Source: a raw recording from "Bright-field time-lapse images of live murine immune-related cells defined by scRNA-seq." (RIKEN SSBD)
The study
The depositors filmed single live mouse cells in bright field, then isolated each with an automated cell picker and profiled it by single-cell RNA sequencing, which gave its type. One set covers three cell lines (T cell, leukemia, hematopoietic progenitor), the other primary blood cells (CD4+ T, CD8+ T and B cells).

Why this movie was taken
It is one of many recordings pairing a cell's appearance over time with its sequenced type; it was not chosen for any event and may be uneventful. The cell was typed as the leukemia line; the lines were imaged as a mixture (inferred from the file name). Greyscale transmitted light, Nikon Ti2-E inverted microscope, 20x objective, one focal plane; there is no fluorescent marker, and brightness depends on optical contrast and focus. 30 frames, 1 min apart, 0 to 29 min. The field is a 32 x 32 µm crop, enlarged 4x to 0.08 µm per pixel, with fixed contrast. The crop appears re-centred on the cell in each frame (inferred), so travel cannot be read. Any other cell in view is of unknown type. No treatment is recorded; medium, temperature and substrate are unknown. No clock or scale bar is visible in the two frames seen.

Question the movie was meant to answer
What do the shape, outline and internal texture of this cell look like over 29 min, and do they change?

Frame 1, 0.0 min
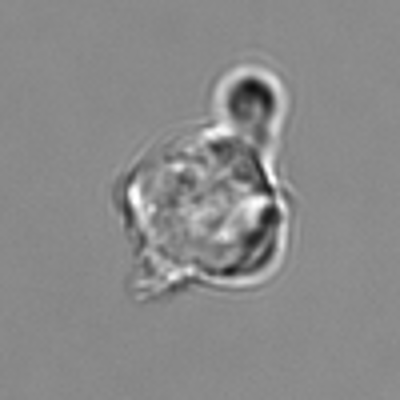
This is a single mouse leukemia cell, a blood-lineage cell that proliferates without normal restraint. In cells of this kind, a contractile actin-myosin cortex beneath the membrane sets the shape: local actin polymerisation pushes out lamellae and ruffles, while myosin tension rounds the body and can drive out blebs where the membrane detaches from the cortex. The nucleus typically fills much of the interior. The recording asks how stable that shape and texture are over 29 minutes in a cell whose type is known from its transcriptome. Without a label, contrast reports only refractive differences and focus.

At the start the cell is far from a smooth resting sphere. Its body, about 12 µm across, carries a rounded knob 4 to 5 µm wide on a neck, a frayed tuft on roughly the opposite side, and a thin, faint margin along one flank that is probably a flattened lamella. The cortex therefore seems to be organised differently around the cell. The knob could be a bleb, a uropod-like tail, or a small attached body; the tuft could be ruffles or retraction fibres. The interior is granular, with folds near one edge, but no nuclear boundary is clear. Dying cells also bleb, yet one frame cannot establish that; whether the knob retracts, persists or multiplies will help.

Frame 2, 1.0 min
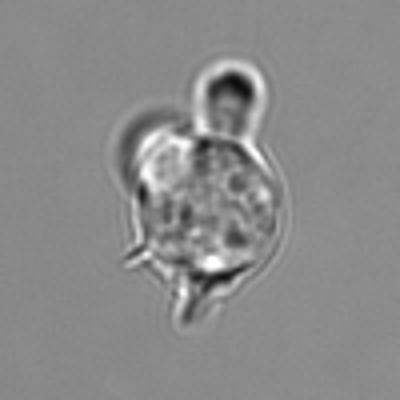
The cell is remodelling its surface within a minute, so its cortex is dynamic, although turning of the body could account for part of the change. The knob persists, but its neck has widened from about 2 to 3 µm and its contents now look continuous with the body. This favours a bleb or uropod-like extension over a separate attached body. Cytoplasm may be moving through the neck, but no flow can be followed.

Beside the knob, where the faint margin lay, the cell now bears a smooth, rounded bulge. Pressure may be lifting membrane from a weakened cortex there, or a lamella may have curled out of the focal plane. Opposite, the frayed tuft has given way to a short spike and a broader, tapered projection, probably actin-supported folds or retraction fibres. The folds near one edge are gone, and small round inclusions, possibly vesicles, stand out. Apoptotic blebbing is also active, so this remodelling alone does not establish health.

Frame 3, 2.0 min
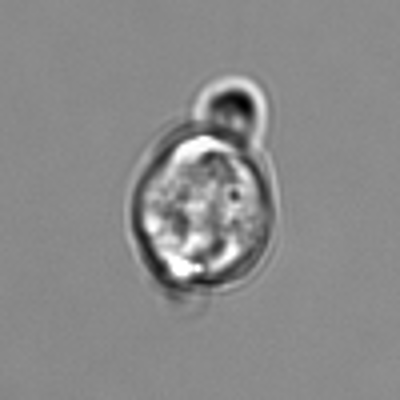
The cell has drawn in most of its surface protrusions and become rounder, probably because actomyosin tension now acts more evenly around the cortex. The spike and tapered projection have gone from the outline, leaving only a faint blurred remnant, and the smooth bulge beside the knob has merged into a nearly continuous contour. A bulge that comes and goes within about two minutes fits a bleb cycle, in which actin and myosin reassemble under the lifted membrane and pull it back; in other cells expansion takes 10 to 30 s and retraction 1 to 2 min (PMC4632591).

The knob persists but stands out about 4 µm rather than 6 µm. It may be retracting, or tilting beneath or above the body: the body's dark rim now crosses its base, making the continuity I described at 1 min less certain. The stronger rim and internal contrast fit a thicker, rounder or slightly lifted body. The knob's own contrast is unchanged, so a focus shift of the whole field is unlikely, though projections outside the focal plane could be missed. The cell shows no obvious fragmentation.

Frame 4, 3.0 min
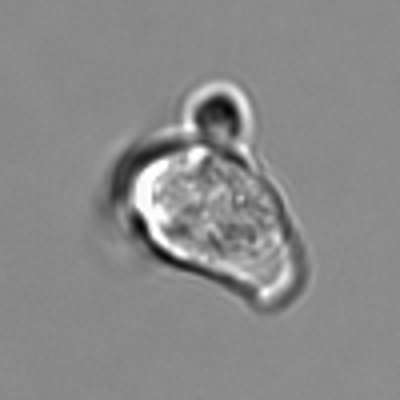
The cell has broken its brief roundness and polarised, so the even cortical tension I suggested at 2 min was at most a passing state. Its body has stretched from about 12 to 17 µm, narrowing into a blunt, granule-containing lobe. Such a change within a minute suggests uneven cortical contractility, with cytoplasm pushed or pulled along a new axis, as in amoeboid movement of other blood cells. The lobe could be a pressure- or actin-driven front, or a contracting rear. The opposite end carries a blurred margin, possibly a ruffle out of focus, so the leading end is unclear.

The knob persists on the flank rather than at either end of the new axis, which weakens the uropod reading. Its long life also fits a simple bleb poorly; a stable protrusion or attached body remains possible. The interior looks finer and more even, but the rim is still heavy, so the cell has probably not flattened; a different layer of it may have come into focus. Coordinated elongation without fragmentation favours a living, motile cell.

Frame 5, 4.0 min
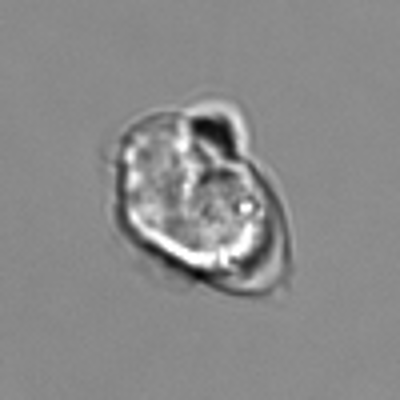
The cell is redistributing its contents rather than simply extending along the axis set at 3 min. Granular cytoplasm has drawn back from the blunt lobe, leaving a smooth, granule-free crescent about 2 µm wide beyond a sharp inner boundary. This could be a clear bleb lifted off the old cortex, where granules have not yet followed, or a thin actin-filled lamella that excludes organelles. Either would fit a front, but the same look could come from a thinned, retracting rear.

At the other end, the cell has swelled beside the knob, so the knob now projects only about 3 µm from a base roughly 6 µm wide. Its broad junction favours a protrusion being absorbed, although overlap of an attached body remains possible. A crease runs inward from that junction, probably a surface fold between lobes; it does not establish division. A compact inclusion now stands out, perhaps a vesicle or lipid droplet brought into focus.

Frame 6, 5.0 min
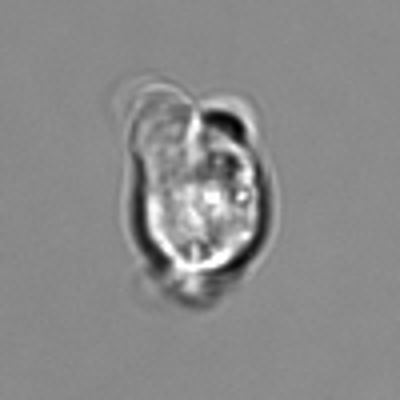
The cell appears to have shifted its protrusive activity to the end beside the knob. There it has pushed out a smooth, thin-rimmed lobe about 5 µm wide, with pale, finely textured contents, while the granule-free crescent at the other end has collapsed. Only a blurred, tapered remnant, about 2 to 3 µm long, remains outside a now strongly rimmed, rounded end. The knob and the compact inclusion kept nearly the same positions relative to each other, so this is mostly reshaping rather than simple turning.

Probably myosin contraction drew in the crescent and helped drive cytoplasm into a region of weaker cortex, with or without actin growth. This favours the new lobe as a front and the puckered end as a retracting rear, but travel cannot be read. The crescent's loss within a minute fits either a healed bleb or a withdrawn lamella.

The knob persists as a low cap. A cleft separates it from the lobe, but with no matching furrow opposite, division remains unsupported.

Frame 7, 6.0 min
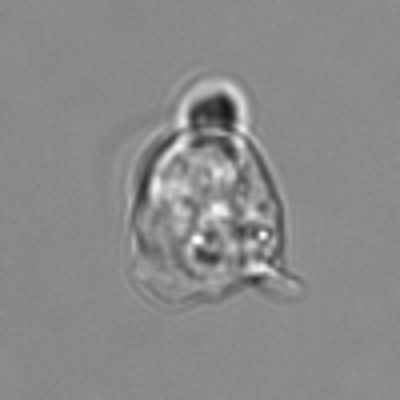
The cell has reversed the polarity I favoured at 5 min: it has withdrawn the smooth lobe beside the knob and spread at the opposite end. There a thin, granule-poor margin and a pointed projection about 3 to 4 µm long replace the puckered edge, so the lobe is better read as a short-lived bleb than an established front. Actin growth probably drives the new margin, with myosin tension narrowing the knob end, though turning of the body could contribute. The body's weaker rim and softer internal contrast fit flattening; the knob's contrast hardly changed, which argues against a focus shift of the whole field.

The knob again stands out about 4 µm, which argues against steady absorption. Lying opposite the spread margin, it now resembles a uropod, but a rim crosses its base, so an attached body remains possible. If the bright inclusion is the same one, its distance from the knob's base has roughly doubled, to 9 µm, consistent with cytoplasm moving toward the spreading end. A rounded structure there may be a vacuole.

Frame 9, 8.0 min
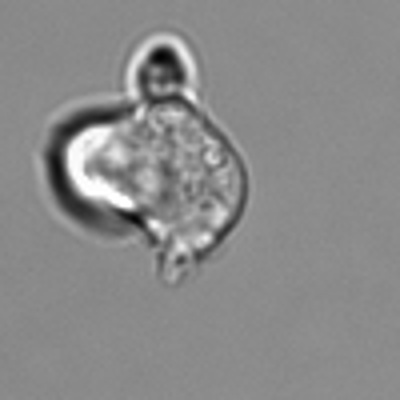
The cell has abandoned the front I proposed at 6 min and is now pushing much of its body out through one flank. By 7 min it had drawn in the thin margin, leaving a concave edge 6 to 7 µm long between two pointed corners, as expected of a cortex under tension between anchored points. That flank was already bowing outward, and by 8 min it had become a broad, smooth lobe, while the edge had gathered into a tuft about 3 µm wide, probably folded membrane or retraction fibres. Contraction there probably drove cytoplasm toward a weaker cortex.

The lobe's heavy rim, beside in-focus granules elsewhere, suggests it is thick or lifted out of the focal plane. Rolling of the body may add to the change.

The knob lengthened first: at 7 min it was a stalk about 5 to 6 µm long whose sides ran smoothly into a flask-shaped body, which favours continuity. By 8 min it lies beside the lobe, not opposite a front, weakening the uropod reading again. A sharp rim now crosses its base, so a narrow neck or an attached body remains possible.

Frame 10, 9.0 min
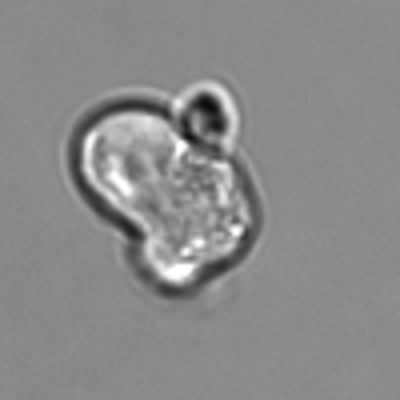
The cell has kept the broad lobe it pushed out by 8 min, so this protrusion is outlasting the one withdrawn between 5 and 6 min. The lobe is now a rounded, finely textured compartment about 8 to 9 µm wide, while granules stay crowded in the rest of the body. Its thinner, more even rim suggests it has come into the focal plane. The smooth interior could be cytoplasm that granules have not entered, or a nucleus that has moved into the lobe; no nuclear boundary settles this. A shallow waist on both flanks may mark cortical tension, but does not establish division.

The knob, the lobe and the tuft's former site have all swung the same way by roughly 15 to 25°, so turning of the whole body explains part of the new outline. At the tuft's site a rounded lobe about 4 µm wide has taken its place, probably because folded membrane refilled with cytoplasm.

The knob remains compact in a cleft beside the large lobe, with a rim still across its base, so its continuity with the body remains unproven.

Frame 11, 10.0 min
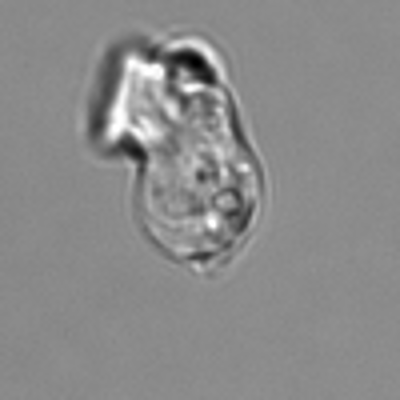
The cell has reversed again, crumpling the broad lobe it kept through 9 min and filling the opposite end. The lobe is now a folded, angular block with a straight edge about 7 µm long between two corners, probably a contracting cortex under tension. Meanwhile, the opposite end has swelled into a smooth, rounded compartment about 10 µm wide, and the whole cell has lengthened to about 19 µm. Myosin contraction beside the knob probably squeezed cytoplasm along this axis. The thin rim of the swollen end fits flattening, while the blurred block may be lifted or tilted out of focus.

The crumpling makes a nucleus filling the lobe at 9 min less likely, although one could have moved out. A clear vesicle or vacuole about 2 µm across now stands out in the swollen end, with a paler margin beyond the granular cytoplasm.

The knob has flattened into a cap, its outer edge running smoothly into the flank. This favours continuity, but overlap remains possible.

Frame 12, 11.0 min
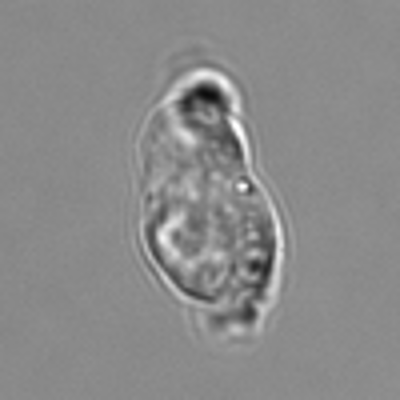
The cell has drawn the crumpled block back into its body, completing the withdrawal that began by 10 min. That flank is now a smooth, thin-rimmed contour around finely textured cytoplasm, as expected if the cortex reeled in the folded membrane, although a tilted lobe settling back into focus would also contribute. The cell is now a single elongated body, about 21 µm long including its end projections.

The knob tapers into both flanks at one tip, and the bright rim across its base has faded. This fits continuity, but a knob tilted over the end of the body would look the same, and the stalk seen at 7 min was clearer evidence. Its terminal position revives the uropod reading, but earlier reversals make that provisional.

At the opposite end, the cell bears a blurred projection about 3 µm long, either a new out-of-focus ruffle or bleb, or gathered membrane. Granules now fill most of that end, the paler margin has gone, and the clear vacuole is no longer distinct. A curved band inside may be a fold or part of the nuclear edge.

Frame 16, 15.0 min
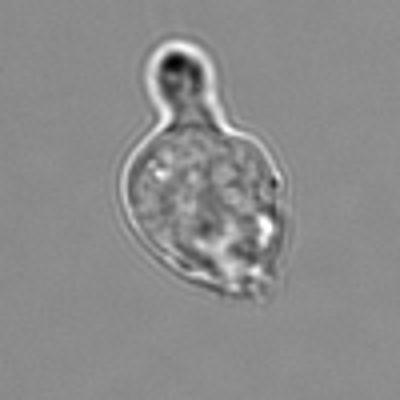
The cell has set up a ruffled end opposite the knob and held that axis from 13 to 15 min, strengthening the uropod reading. First, at 12 min, a granular lobe about 7 µm wide bulged from one flank, and by 13 min the body had reabsorbed it. The far end then frayed and, by 14 min, fanned into two ruffled corners around a concave edge, probably actin-driven folds. By 15 min the cell had withdrawn one corner and rounded to about 13 µm, keeping only one frayed patch.

Meanwhile the knob rose from a low cap to a granular stalk about 6 µm long, close to its form at 0 min. It was therefore not being absorbed at 10 to 11 min; it was probably shortened or tilted. Its sides run smoothly into the body, favouring continuity, but a dark arc crosses its base. An inclusion, if the same one, moved from about 4 to 8 µm from that base, consistent with cytoplasm shifting toward the ruffles. Myosin probably narrows the stalk.

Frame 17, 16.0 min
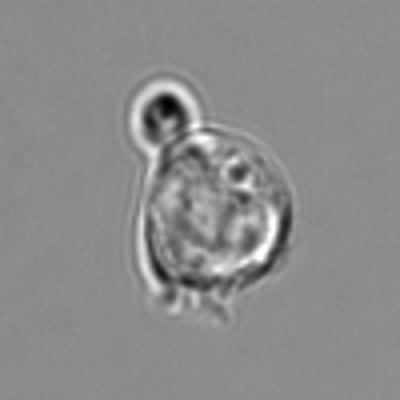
The cell has shortened its stalk while keeping protrusions roughly opposite, so the axis held since 13 min survives but is less symmetrical. The stalk was about 6 µm long at 15 min; now only its rounded head, about 4 µm across, stands out. The body has swelled into a smooth, thin-rimmed shoulder beside it. Probably cytoplasm refilled the neck region as the cortex there relaxed, although tilting of the stalk could also shorten it. The dark line across its base again leaves continuity with the body unproven.

The knob now sits off-centre, above a nearly straight flank that may be a cortex under tension. At the far end, the single frayed patch has become a row of short projections about 2 µm long, probably actin-rich folds or retraction fibres. A front and a withdrawing edge both remain possible.

A ringed structure about 2 to 3 µm across now stands out near the shoulder, perhaps a vacuole brought into focus. The heavy curved rim near the projections suggests a thick or folded margin.

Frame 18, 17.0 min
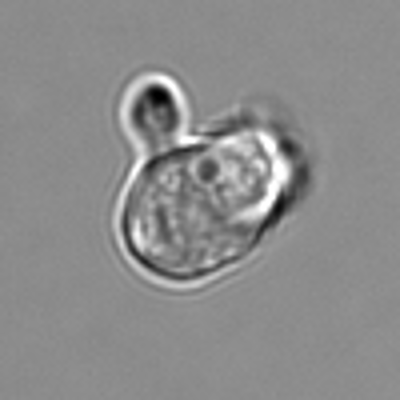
The cell has lost the axis I described as surviving at 16 min: it has smoothed the end opposite the knob and moved its surface activity to the former shoulder. Within a minute, the row of short projections gave way to a rounded, sharply rimmed end, while a blurred, folded cap about 2 to 3 µm deep appeared around the shoulder. The knob barely changed direction, so simple in-plane turning cannot explain this, although rolling could contribute. Probably the cortex withdrew the old projections as actin-driven ruffles or blebs formed at the shoulder. The body has lengthened to about 15 µm along this new axis.

The knob is again a stalk about 6 µm long, so its shortening at 16 min was reversible or a tilt. Lying beside the new axis, it fits a uropod less well; a rim still crosses its base. The ringed inclusion, about 2 µm across, is probably the same one: it persists as a discrete vacuole or droplet, now nearer the knob.

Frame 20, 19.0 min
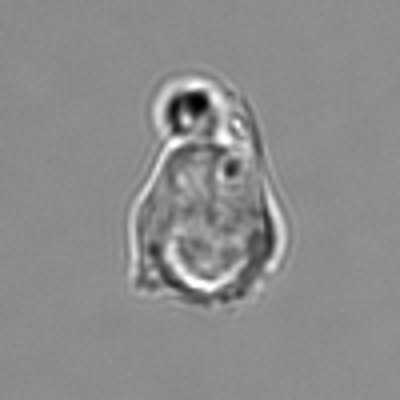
The cell has restored the axis I called lost at 17 min: by 19 min it is pear-shaped, about 18 µm long, with the knob at its narrow end and a broad, uneven margin opposite. First, by 18 min, the folded shoulder cap had given way to a rounded, granule-containing lobe about 8 µm wide, so it was probably an expanding bleb or a fold filling with cytoplasm. In the same minute a ragged tuft, likely actin-rich ruffles, appeared far from the knob. The lobe then collapsed to a thin, folded strip alongside the knob while the far end widened to about 12 µm. Contraction near the knob probably pushed cytoplasm that way, though rolling could contribute.

This return revives the uropod reading, but the margin could still be retracting. The bright arc inside it may mark a fold or the body's thicker edge. The knob is again a compact head, its junction obscured by a rim. The inclusion, if the same one, stays 3 to 4 µm from the knob's base.

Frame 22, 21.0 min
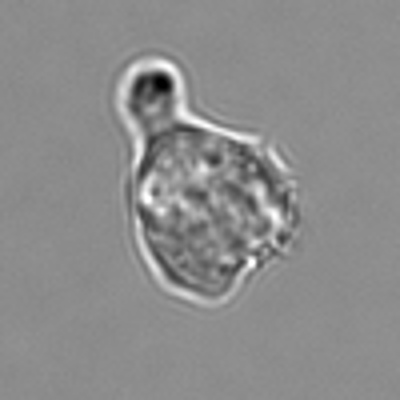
The cell has moved its ruffling from the end opposite the knob onto one flank, so the axis restored at 19 min was again brief. By 20 min it had absorbed the folded strip beside the knob into a smooth, bulging shoulder, while the broad far margin gathered into two short spikes, probably retraction fibres or actin-rich folds. This supports withdrawal of that margin. By 21 min a smooth lobe occupies the far end, and a frayed edge about 9 µm long has formed beside it, probably through new actin-driven ruffling. The knob kept nearly the same direction, so in-plane turning cannot explain the shift, though rolling could.

The knob has re-emerged as a stalk about 5 µm long. At 20 min its contents graded into the body without the earlier rim, strengthening continuity, although a partial dark line returns at 21 min. The nearly straight flank between stalk and ruffles suggests cortical tension. The bright internal arc vanished within a minute, favouring a transient fold or thick edge.

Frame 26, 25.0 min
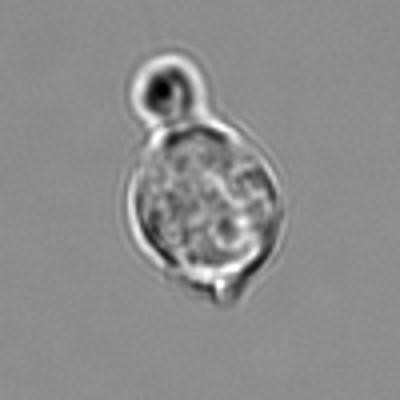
The cell has gone through another cycle of spreading and withdrawal, ending nearly as round as at 2 min. By 22 min the frayed flank had drawn out into a thin wedge about 5 µm long, supporting my reading of active protrusion. A second folded patch lay opposite the knob, with a concave edge between them, as at 14 min. By 23 min the cell had withdrawn the wedge and gathered its folds opposite the knob. That tuft narrowed by 24 min, then collapsed to a cap with a spike about 2 to 3 µm long. Probably local actin growth spread the edge, then cortical contraction reeled it in.

Beside the knob, a thin-edged, angular lobe appeared at 24 min and was absorbed by 25 min, resembling a brief bleb or fold. The knob outlasted both, but its dark core shifted, so its contents moved or it turned. At 24 min its stalk looked continuous with the body; the dark band now across its base leaves that unresolved.

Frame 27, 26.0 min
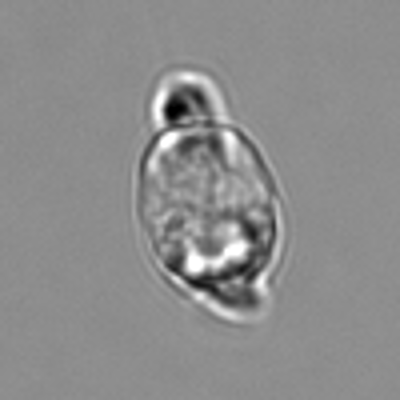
The cell has left its brief roundness of 25 min and is extending again opposite the knob, so withdrawal there was incomplete. The small cap and spike have become a smooth, wedge-like lobe about 6 µm wide and 2 to 3 µm deep, drawn toward one side. Its even edge fits a fold refilling with cytoplasm, or a curling lamella, better than fresh ruffles. A bright arc just inside it, already faint at 25 min, probably marks the thick body edge or fold where the lobe begins, though closely packed vesicles are possible.

The knob end has squared into two shoulders with paler pockets, perhaps cytoplasm without granules. The knob itself stands out about 4 µm rather than 5 to 6 µm, but its dark core survives, suggesting tilt or partial shortening rather than loss. A line now runs straight across its base, again weakening continuity. The rim has changed from bright to dark mainly around this half, so uneven tilt or focus contributes to the shoulders and finer texture.

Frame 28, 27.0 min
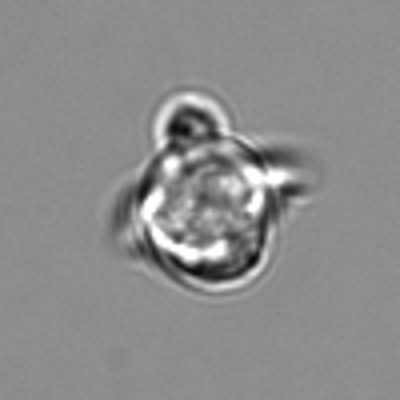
The cell has rounded up again, drawing in the wedge-like lobe and shortening its body from about 15 to 12 µm, probably as cortical tension reeled in the membrane opposite the knob. That end is now smooth and heavily rimmed, while blurred projections have appeared on both flanks, about 4 µm long on one side and 2 to 3 µm on the other. They may be ruffles or folds above or below the focal plane. The knob kept nearly the same direction, so in-plane turning cannot explain the switch, although rolling could have carried the wedge to one flank.

The bright arc has outlived the lobe and spread into a broken ring just inside the outline. This weakens my reading of it as a fold at the lobe's base and favours refraction by a thicker, rounder body; peripheral vesicles or a nuclear margin remain possible.

The straight line across the knob's base has broken up, modestly favouring continuity. The cell still shows no obvious fragmentation.

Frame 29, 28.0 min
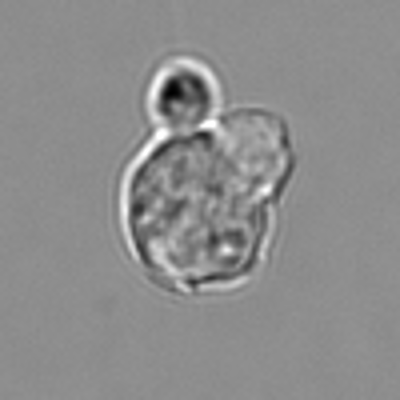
The cell has converted one of its two blurred flank projections into a smooth, rounded lobe beside the knob, about 6 to 7 µm wide, and drawn in the other. Because the lobe occupies the same flank, the projection was probably a membrane fold that refilled with cytoplasm, as around 18 min, or a bleb inflated where the cortex was weak. Its pale, finely textured contents merge with the body without a dividing line, while coarser granules remain behind. Cortical tension elsewhere could have supplied the pressure, though rolling could also bring a lobe into view.

The bright inner ring has almost vanished within a minute, while the knob's contrast changed little. This favours refraction by a thicker, rounder or lifted body that has since settled, over a nuclear margin or a focus shift of the whole field.

The knob again stands out 5 to 6 µm and keeps its dark core, so its shortening was reversible or a tilt. Grey material spans its roughly 3 µm neck, but a dark rim still passes beneath, leaving continuity unproven.

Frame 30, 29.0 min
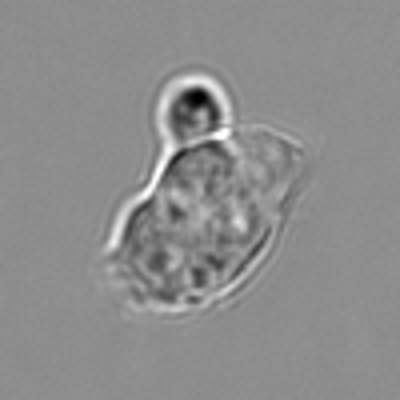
The cell is flattening the rounded lobe beside the knob into a thin, angular sheet and fraying at roughly the opposite end, stretching to about 19 µm between them. The lobe's heavy rim has become a faint edge drawn to a point, while the thicker granular body shows its own border behind it. This fits a lamella spreading by actin growth better than the inflating bleb I offered at 28 min, though a bleb emptying could look similar. The frayed edge, about 5 µm long, may be ruffles or retraction fibres, so the front is unclear. The once-convex flank between knob and fray has dented inward, probably under cortical tension.

A bright line now spans the knob's whole base, weakening continuity, although one side still runs smoothly into the flank.

Over 29 min the cell repeatedly remodelled its outline and texture without rounding to a stable sphere or visibly fragmenting. No polarity held throughout, yet frayed or thin margins kept returning to the end roughly opposite the knob, at about two thirds of the time points, so the axis through the knob was a recurring one. Only the knob lasted throughout; its nature remains unresolved.

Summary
This mouse leukemia cell kept remodelling its surface for 29 min. It held no polarity throughout, but frayed or thin margins kept returning to the end roughly opposite its knob, at about 20 of 30 time points. Probably, local actin growth spreads thin margins and ruffles, while actomyosin tension rounds the body, reels in folds and drives cytoplasm into blebs where the cortex is weak. No marker tests this. Rolling, or the body rising and settling, could account for some changes; the knob's steady contrast makes focus shifts of the whole field unlikely.

The cell rounded by 2 min, stretched to about 17 µm at 3 min, then pushed out a smooth lobe beside its knob at 5 min and withdrew it by 6 min. A broader flank lobe lasted from 8 to 9 min and crumpled by 10 min, leaving an elongated cell at 11 min. The cell frayed opposite the knob from 13 to 16 min and from 18 to 20 min, along a flank at 21 min, and opposite the knob again from 22 to 26 min, the longest run, with a flank wedge at 22 min. It rounded near 25 and 27 min and ended with a thin sheet beside the knob. The knob outlasted every other protrusion. No division or obvious fragmentation was seen.

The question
The movie answers this clearly for outline, but only partly for texture and mechanism. The cell is typically a granular body about 12 to 15 µm across, stretching at times to about 20 µm, with a compact knob 4 to 5 µm wide. Its outline changes within single minutes: tufted at 0 min, lobed at 5 min, elongated at 11 min, frayed along one flank at 21 min, and both spread and frayed at 29 min. Fine-textured, granule-poor lobes come and go beside coarser cytoplasm (5 and 29 min), so contents probably redistribute, but a single focal plane also alters texture as the body changes height. A nuclear boundary was never certain. Three other cells of this line in the set range from a still, round cell to similarly restless ones, and none keeps such a knob, so neither the activity nor the knob is uniform in the line.

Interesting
1. The knob persists while nearby protrusions turn over within minutes. I am sure it persists, but not what it is. A stalk whose sides run into the body (7, 15, 20 and 24 min) favours a stable protrusion such as a uropod, but lines across its base (26 and 29 min) leave an attached fragment or apoptotic body possible. Confocal stacks with membrane, DNA and uropod markers such as CD50, which marks the uropod of polarised human leukemia cells (PMC7010256), plus photobleaching of a cytoplasmic dye across the neck, would test this. An attached body could also add foreign RNA to the profile.

2. Fraying wanders but returns opposite the knob. Migrating T cells carry an actin-rich front and a rear uropod, and bleb without a stable uropod when their microtubules are disrupted (PMC2808253). This cell may be weakly polarised in that way, perhaps from poor adhesion or no guiding cue, but the frayed end could be a retracting tail. I am fairly confident of the recurrence, not of its meaning, because travel cannot be read. Uncropped tracking, with and without a chemokine gradient, would show which end leads.

3. Granule-poor lobes may be blebs (5 min) or lamellae (29 min). I have low confidence in separating them. Joint membrane and F-actin imaging, with myosin or Arp2/3 inhibition, could.

